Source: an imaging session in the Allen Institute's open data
# Inhibitory neurons in visual cortex keep reporting a picture that does not move

Visual cortex is usually studied with things that flash or drift, and its inhibitory neurons are usually described as unselective. In this session a mouse faced a motionless pattern of stripes for up to 83 seconds at a time, and its inhibitory neurons went on reporting which pattern it was. Twenty to thirty seconds after a pattern appeared, one second of their activity identified it, out of four, 96% of the time. They even separated patterns whose stripes ran in the same direction.

Halfway through the hour the mouse stopped working for water. That made little difference to what these cells reported about the screen. Movement mattered far more: fidgets recruited more of them than changes of picture did. And when the mouse fell completely still, a small group of cells near the cortical surface slowly switched on.

## The circuit and the experiment

Inhibitory neurons release GABA and control how strongly the surrounding excitatory cells respond. Other work divides them into a few families. Parvalbumin cells inhibit the bodies of excitatory cells, and somatostatin cells inhibit their dendrites. VIP cells mainly inhibit somatostatin cells, and so can release the circuit from inhibition. Neurogliaform cells, common near the surface, spread GABA diffusely.

Here all the families were targeted with the calcium indicator jGCaMP8s, in one female mouse about four months old. The recording cannot tell them apart, so every family name attached to a group below is a guess. Eight planes in primary visual cortex, each 400 µm wide and 30 to 294 µm deep, were imaged 9.5 times a second. They span layers 1 to 3 and yielded 469 cells with clear, stable signals, counting once any cell seen in two planes. Activity is given as percent change in fluorescence (ΔF/F), and differences as percentage points.

The mouse, head-fixed on a wheel, was at an early stage of learning to detect changes. A stationary grating stayed on the screen and, at unpredictable moments, turned by 90°. A lick within a second earned water, and licking too soon postponed the change. There were 266 changes among four gratings, at 0°, 90°, 180° and 270°.

For the first 30 minutes the mouse was eager and impatient, starting a bout of licks about every 3.6 seconds. It caught 69 of 83 changes (83%), with a median delay of 0.51 s. Its licking rhythm alone would have caught about 41%, so it was using the screen. Then it quit abruptly and caught only 14 of the remaining 166. The other 17 changes came with free water. The mouse never ran, and only rocked its wheel in brief jerks.

## 1. Preferences among still pictures do not fade

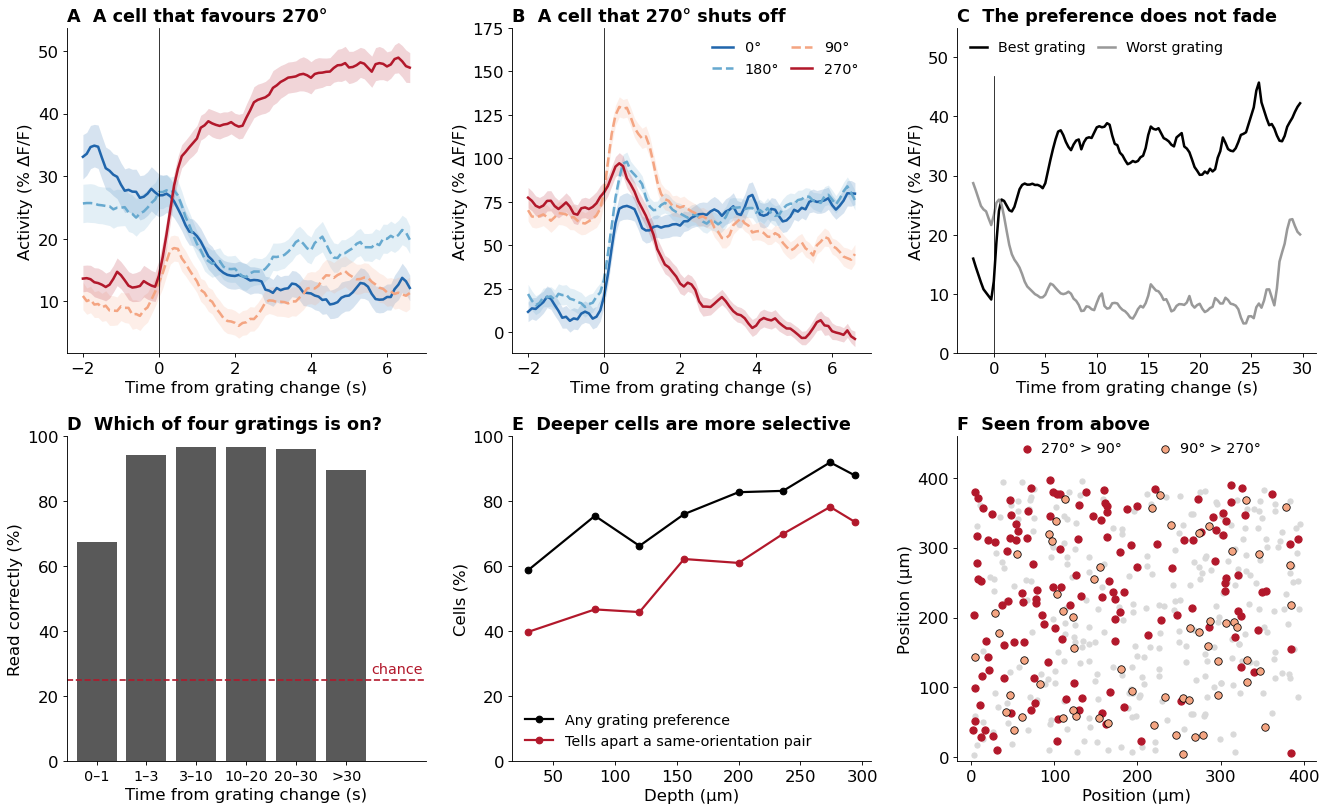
Three to six seconds after a change, 364 of the 469 cells (78%) had settled at a level that depended on which grating was showing. Some were held up by one grating (panel A) and others were held down (B).

These differences lasted. Panel C follows the most selective quarter of cells through the first half of the session, with each cell's best and worst grating judged from the second half. At 3–6 s they averaged 29% ΔF/F for the best grating and 11% for the worst. At 20–45 s the values were 34% and 9%.

On data it had not been trained on, a readout of all cells named the grating correctly 96% of the time between 10 and 30 s, and 89% in the twelve presentations that lasted longer (D). Chance was 25%. It scored only 67% in the first second, while calcium from the previous picture still lingered, but a readout trained on that second alone reached 94%. The information lay in which cells were active, since the population average alone scored only 30%.

The longest presentations arose because the mouse kept licking, but body movements were not needed to refresh the signal. In 14 presentations during which it stayed motionless, selective cells still averaged 29% for their best grating and 4% for their worst after 10–24 s. When the mouse had been still for ten seconds and the grating was at least three seconds old, the readout was at least 98% correct. Nor did the code depend on the task: a readout trained while the mouse worked was 87% correct after it quit.

The likely source is continuing drive from the visual pathway, perhaps sustained by small eye movements that the wheel cannot register. The consequence, if calcium reflects GABA release, is that each standing picture sets its own lasting pattern of inhibition.

## 2. Stripe position seems to matter as much as orientation

Turning a stationary grating by 180° leaves its orientation unchanged and can only shift where the light and dark stripes fall, here by an unknown amount. A cell that cared about orientation alone would treat 90° and 270° alike, and likewise 0° and 180°. Yet 278 cells (59%) distinguished the members of at least one of these pairs, about as many as distinguished the two orientations (265, or 57%). The cell in panel B stays active for 90° and falls to baseline for 270°.

The preferences were lopsided. The 270° grating was best for 202 of the 364 selective cells, and 0° for only 16. But one grating was not simply more arousing than the rest. While 139 cells preferred 270° to 90°, another 59 preferred the reverse, and these lay a median of 36 µm from a cell of the first kind. The effect survived discounting movement and shared activity. It also remained in 269 cells after fully subtracting the glow of the neuropil, the surrounding mesh of axons and dendrites.

This sensitivity grew with depth (E), from 44% of cells in the three shallowest planes to 74% in the three deepest. The gradient held among cells of similar signal quality. There was also a loose map (F). The balance between 90° and 270° shifted from one side of the field to the other, weakly among cell bodies (correlation with position 0.26) and strongly in the neuropil of the five deepest planes (0.80–0.87).

The probable explanation is that this patch of cortex looks at a small part of the screen, where a shift of the stripes changes the local layout of light and dark. Cells that pool nearby inputs could lose much of their orientation tuning and still keep that information. Deeper cells, closer to the layer that receives the thalamus, may inherit more of it. The opposite preferences of neighbours suggest that pooling is also selective. That fits the finding that parvalbumin cells, though broadly tuned, are most strongly connected with excitatory cells that share their responses (Znamenskiy and colleagues, 2024, Neuron).

## 3. The first response to a change ignores whether the mouse will act

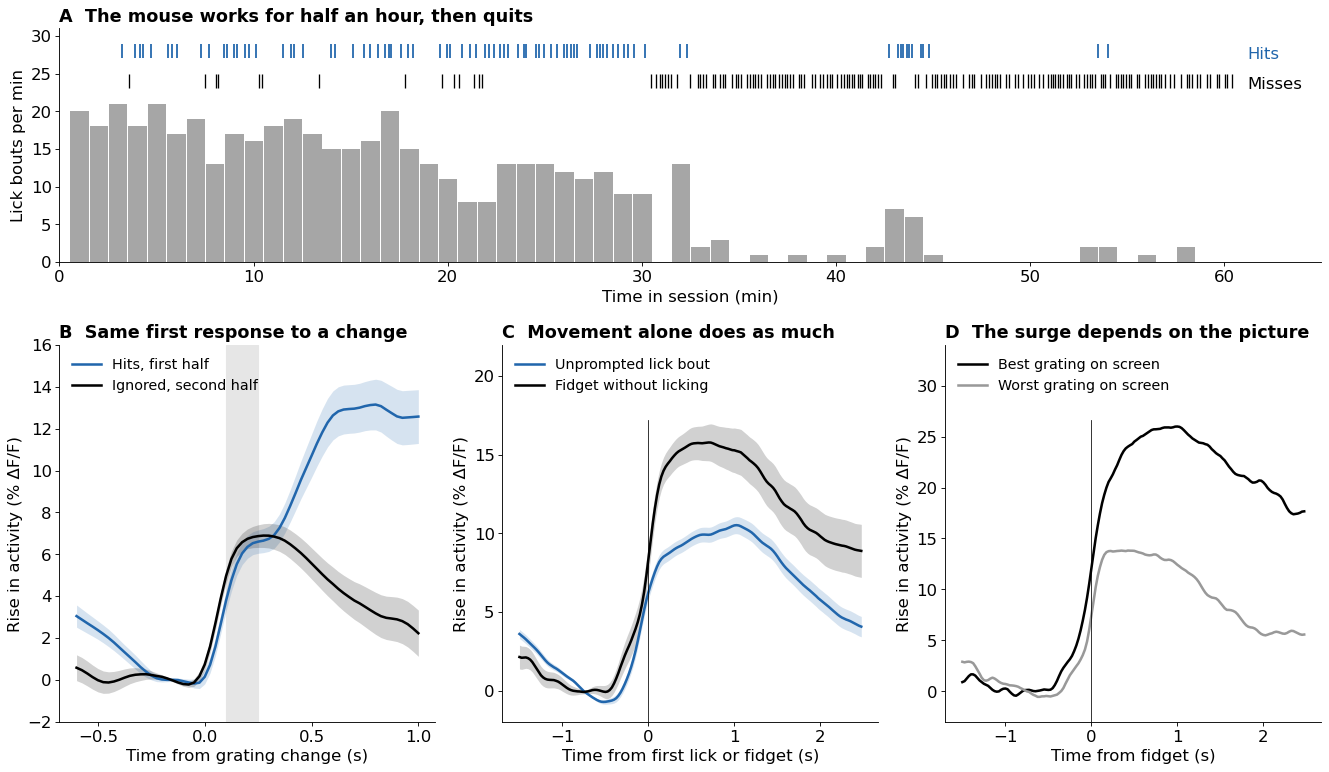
The mouse's loss of interest (panel A) allows changes it answered early in the hour to be compared with changes it ignored later. Across 151 ignored changes, 315 cells (67%) were briefly excited, or about half after full neuropil subtraction, and 18 were suppressed. The population reached half its peak in about 0.1 s and peaked at about 0.25 s. In the two deepest planes 92% of cells were excited, against 52% between 84 and 200 µm and about 70% in the shallowest plane. Sham changes in the same period excited none.

Panel B compares trials in which the wheel stayed still around the change. From 0.1 to 0.25 s, activity rose by 5.6 points on 27 hits and by 6.2 points on 94 ignored changes, with a standard error of about 0.5 for each. The same cells responded in both cases (correlation 0.89), and no single cell differed reliably. The traces parted only after about 0.3 s, when a second wave accompanied the lick.

So the change still reached these cells at full strength after the mouse quit. The first wave is probably feedforward visual drive, and the decision to stop working probably acted elsewhere. This describes a beginner with a very conspicuous stimulus, and may not hold for an expert or for faint changes.

## 4. The mouse's own movements drive more cells than a change does

The impatient mouse produced 292 isolated lick bouts while nothing happened on the screen. These excited 421 cells (90%), and the population rose by 8.4 points over half a second, against 5.7 for an ignored change (C). Licking itself was unnecessary. Eighty-two fidgets without licks, nearly all in the second half, excited 437 cells and raised activity by 13.7 points.

The rise began about 0.3 s before the tongue touched the spout. That looks like preparation, but almost every bout came with a jerk of the wheel, which on average began just as early. Timed from the first detectable wheel movement, the cells led by only about 0.2 s, or two imaging frames. They accompany the start of a whole-body action and give little advance notice of it.

The surge also depended on the picture (D). In the most selective quarter of cells, a fidget added 25 points when the cell's best grating was showing and 13 when its worst was. For lick bouts the figures were 14 and 9. Movement therefore lifted most cells and also widened their existing preferences. Displacement of the brain under the microscope would not readily produce such broad, seconds-long increases. Some diffuse signal does contribute, but 356 cells still responded to lick bouts after full neuropil subtraction.

Two mechanisms are plausible. An arousal or motor signal could amplify the standing visual input. Or the eyes could move and sweep the stripes across the retina. Head-fixed mice make rapid eye movements when they try to turn their heads (Zahler and colleagues, 2021, eLife), and such eye movements bring both visual and non-visual input to this area (Miura and Scanziani, 2022, Nature). Without eye measurements the two cannot be separated here.

## 5. A quarter of the cells spend most of the task suppressed

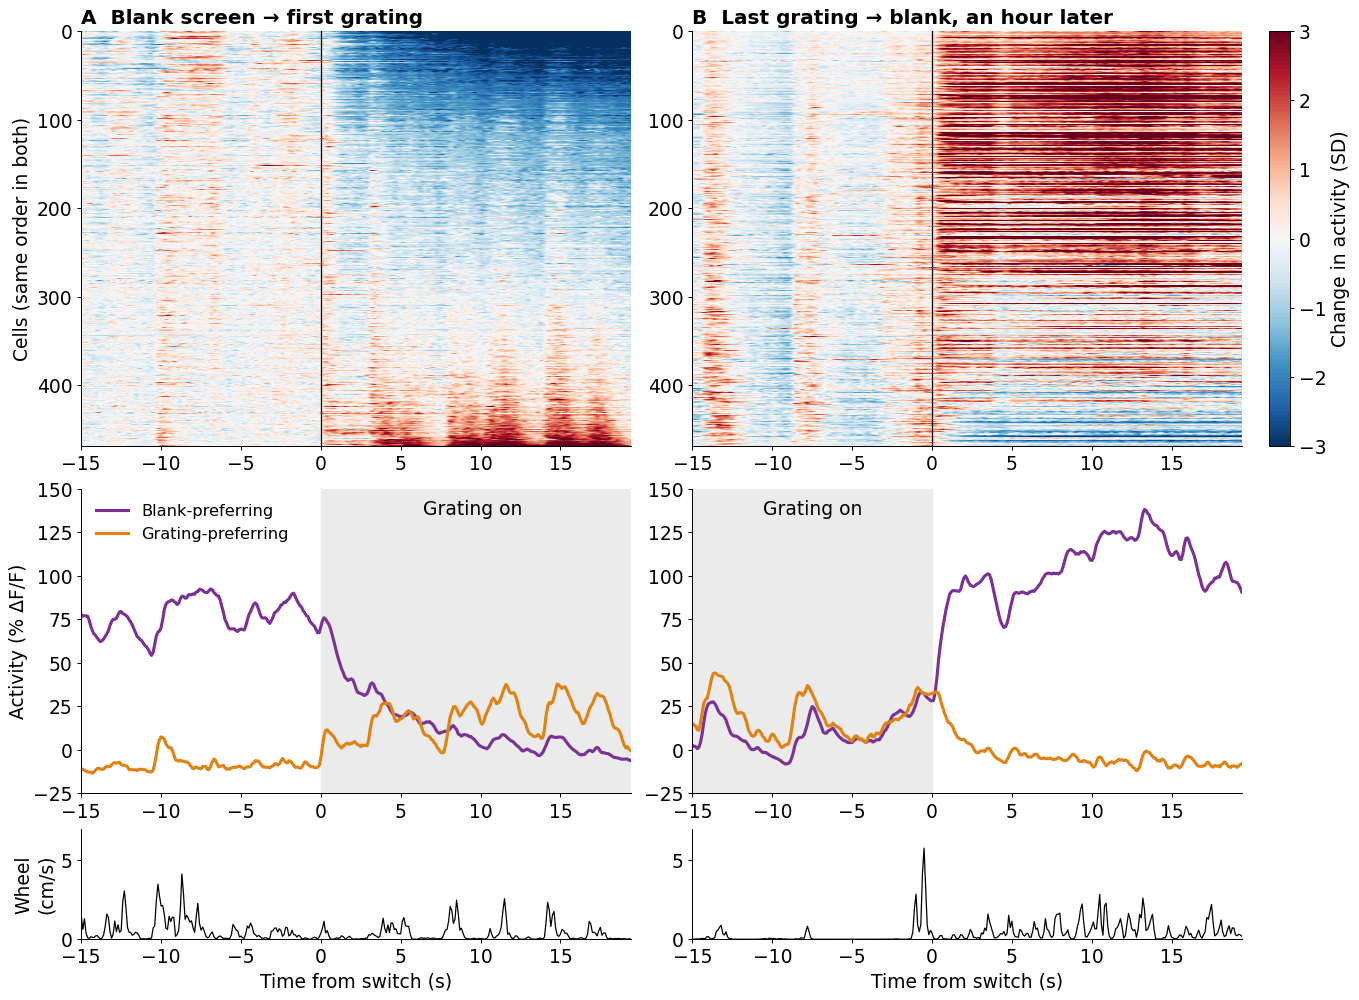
The recording includes 20 seconds before the first grating and 20 after the last, when the screen was presumably blank and of unknown brightness. When the first grating appeared, 148 cells dropped by more than one standard deviation of their own activity (panel A). When the last grating vanished, 118 of them (80%) rose by more than that amount, compared with 38% of the other cells (B).

These 118 blank-preferring cells averaged 77% ΔF/F on the opening blank, 25% through the task and 108% on the closing blank. Their release was half complete in 0.7 s and lasted until the recording ended. They made up 36% of cells between 84 and 156 µm, but 14% in the three deepest planes.

Their suppression wore off when a grating stood for long. In all twelve of the longest presentations they climbed, on average from 12% ΔF/F at 3–20 s to 41% after 30 s, with no increase in wheel movement. The other cells rose less, from 13% to 22%. Whatever holds them down may slowly adapt, although growing arousal during the wait could also contribute.

Only 14 cells did the opposite as strongly at both transitions, half of them in the deepest plane. A looser group of 76 moved in that direction both times by any amount, about twice as many as chance would give. These grating-preferring cells responded strongly to changes during the task, by 12.6 points against 1.9 for the blank-preferring cells.

Each transition happened only once, the first followed by free water and the last by licking and fidgeting, so arousal probably contributed. It is unlikely to be the whole story. The 148 cells picked from the opening transition alone were more active on the closing blank than in any 15-second stretch of the task, although their highest stretches matched the opening blank.

The pattern resembles a known opposition. High-contrast drifting gratings drive somatostatin cells and suppress many VIP cells, and the two families inhibit each other (Millman and colleagues, 2020, eLife). A rarer family, the Sncg cells, is also suppressed by gratings (Bugeon and colleagues, 2022, Nature). The blank-preferring group probably contains VIP cells and some of these. The two groups were not a simple seesaw, however. During the task they tended to rise and fall together (correlation 0.28), probably because movement drove both.

## 6. A few superficial cells switch on during long stillness

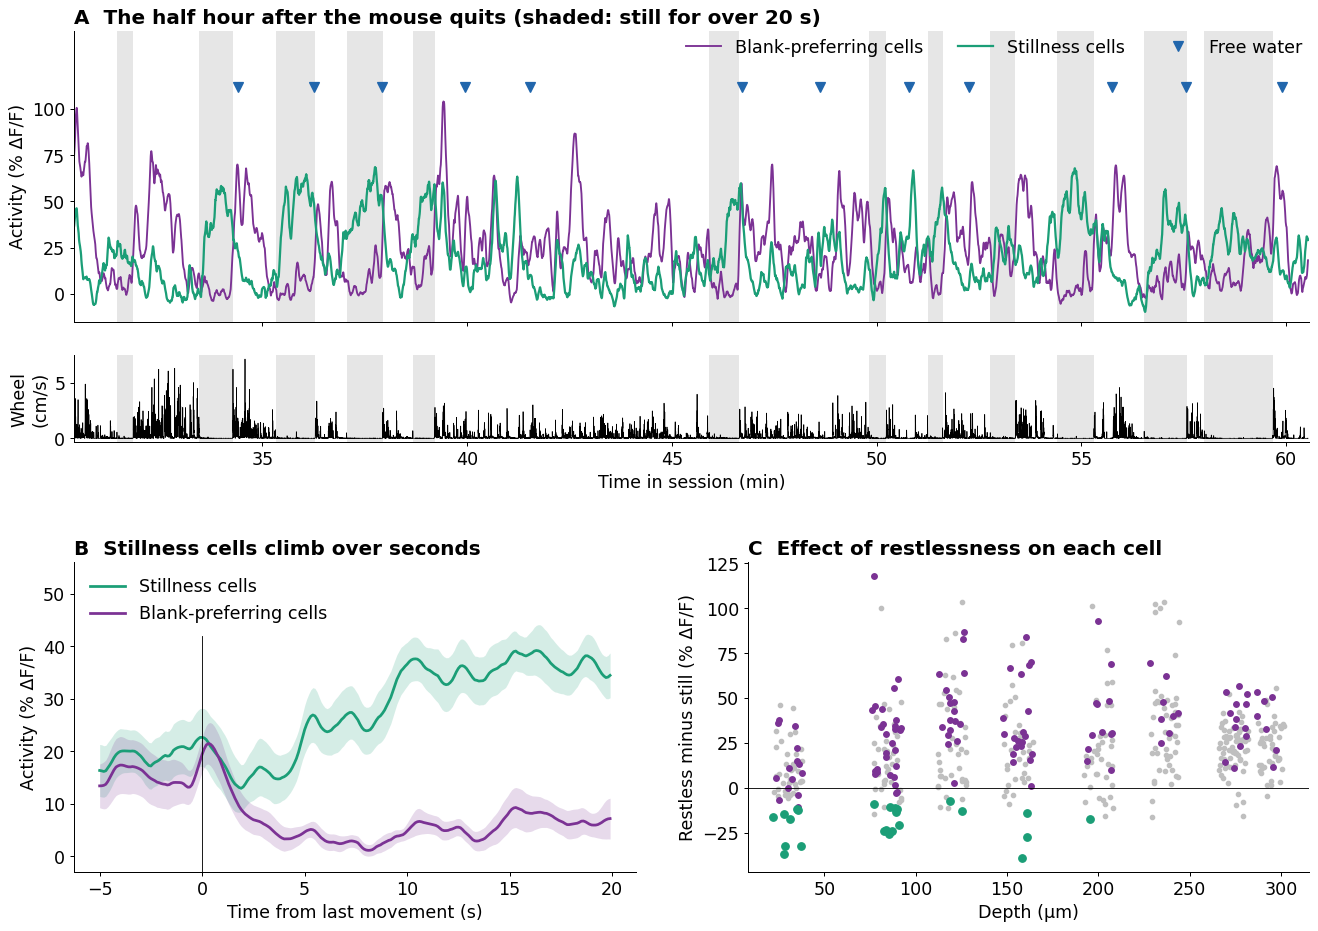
After quitting, the mouse alternated between restless spells and stillness that could last more than a minute (panel A). During restlessness 377 cells (80%) were more active. The blank-preferring cells gained a median of 37 points, against 15 for the grating-preferring cells. Cells that the picture held down could thus be partly released by the animal's state.

About forty cells went the other way. In 24 of them the effect was also visible before any neuropil correction, so it was not a product of subtracting a brightening background. These stillness cells averaged 32% ΔF/F when the mouse was still and 13% when it was restless. Twenty lay within 120 µm of the surface, and none was among the 175 cells in the three deepest planes (C).

They did not switch on as soon as movement stopped. On average they stayed low for about five seconds and then climbed to a plateau by about ten (B). Cells chosen from one part of the recording repeated this in the other, rising in 12 of the 13 still spells longer than 20 s, from 14% to 36% on average. Their brief calcium fluctuations grew as well, which argues against a slow shift in focus.

They were no mirror image of the blank-preferring cells. The two groups parted in long still spells, but their correlation was only −0.13 over the second half, and +0.42 while the mouse worked. Like most of their neighbours, all but one were also excited by lick bouts, 17 of them even after full neuropil subtraction.

The same cell can therefore rise with a movement over a fraction of a second and fall with movement over tens of seconds. A reasonable guess is that fast excitation shared with its neighbours rides on a slower influence, such as a neuromodulator that takes seconds to subside. In work that identified cells by their genes, those most active in resting, synchronized states included one neurogliaform subtype and a putative layer 1 VIP type (Bugeon and colleagues, 2022). Both are candidates at this depth. Whether this mouse was drowsy is unknown.

## 7. Earned water and errors add little of their own

Reward activates most VIP cells across the cortex in mice learning an auditory task (Szadai and colleagues, 2022, eLife), so a broad reward response might be expected here. Earned water did not produce one. Between 0.8 and 2 s after it, only 13 cells were more active than a change plus an unrewarded lick would predict, and a few dozen were less active. About 30 exceeded the prediction in the first 0.8 s. Water always came with a change and licking, so this holds only if those two responses simply add.

Free water after the mouse had quit was different. Across twelve such drops the blank-preferring cells rose by 16 points over the next few seconds, whereas they fell by about 4 after ignored changes. The other cells rose by 12. These drops often roused the mouse, and movement could explain much of the rise, so a response to unexpected reward remains possible but unproven.

The blank-preferring cells also seemed to foretell errors. While the mouse was still working, they averaged 41% ΔF/F just before its 14 misses and 22% before its hits. However, the wheel was moving four times as much before misses, and with that taken into account the cells predicted nothing further in this small sample. The mouse tended to miss when it was already fidgeting, and the cells probably reported the fidgeting.

## What this adds up to

In this one mouse, early in training, inhibitory activity in the upper layers was governed mainly by what was on the screen and by how recently the animal had moved. The balance varied with depth. Deeper cells more often signalled changes and the layout of the stripes, while shallower cells were more often suppressed by the picture or recruited by stillness. Whether the mouse acted on a change, and whether it was paid, added little that could be separated from the movements involved. Excitatory cells were not recorded, so it remains open whether the lasting pattern of inhibition mirrors a lasting excitatory image or is what keeps that image quiet.

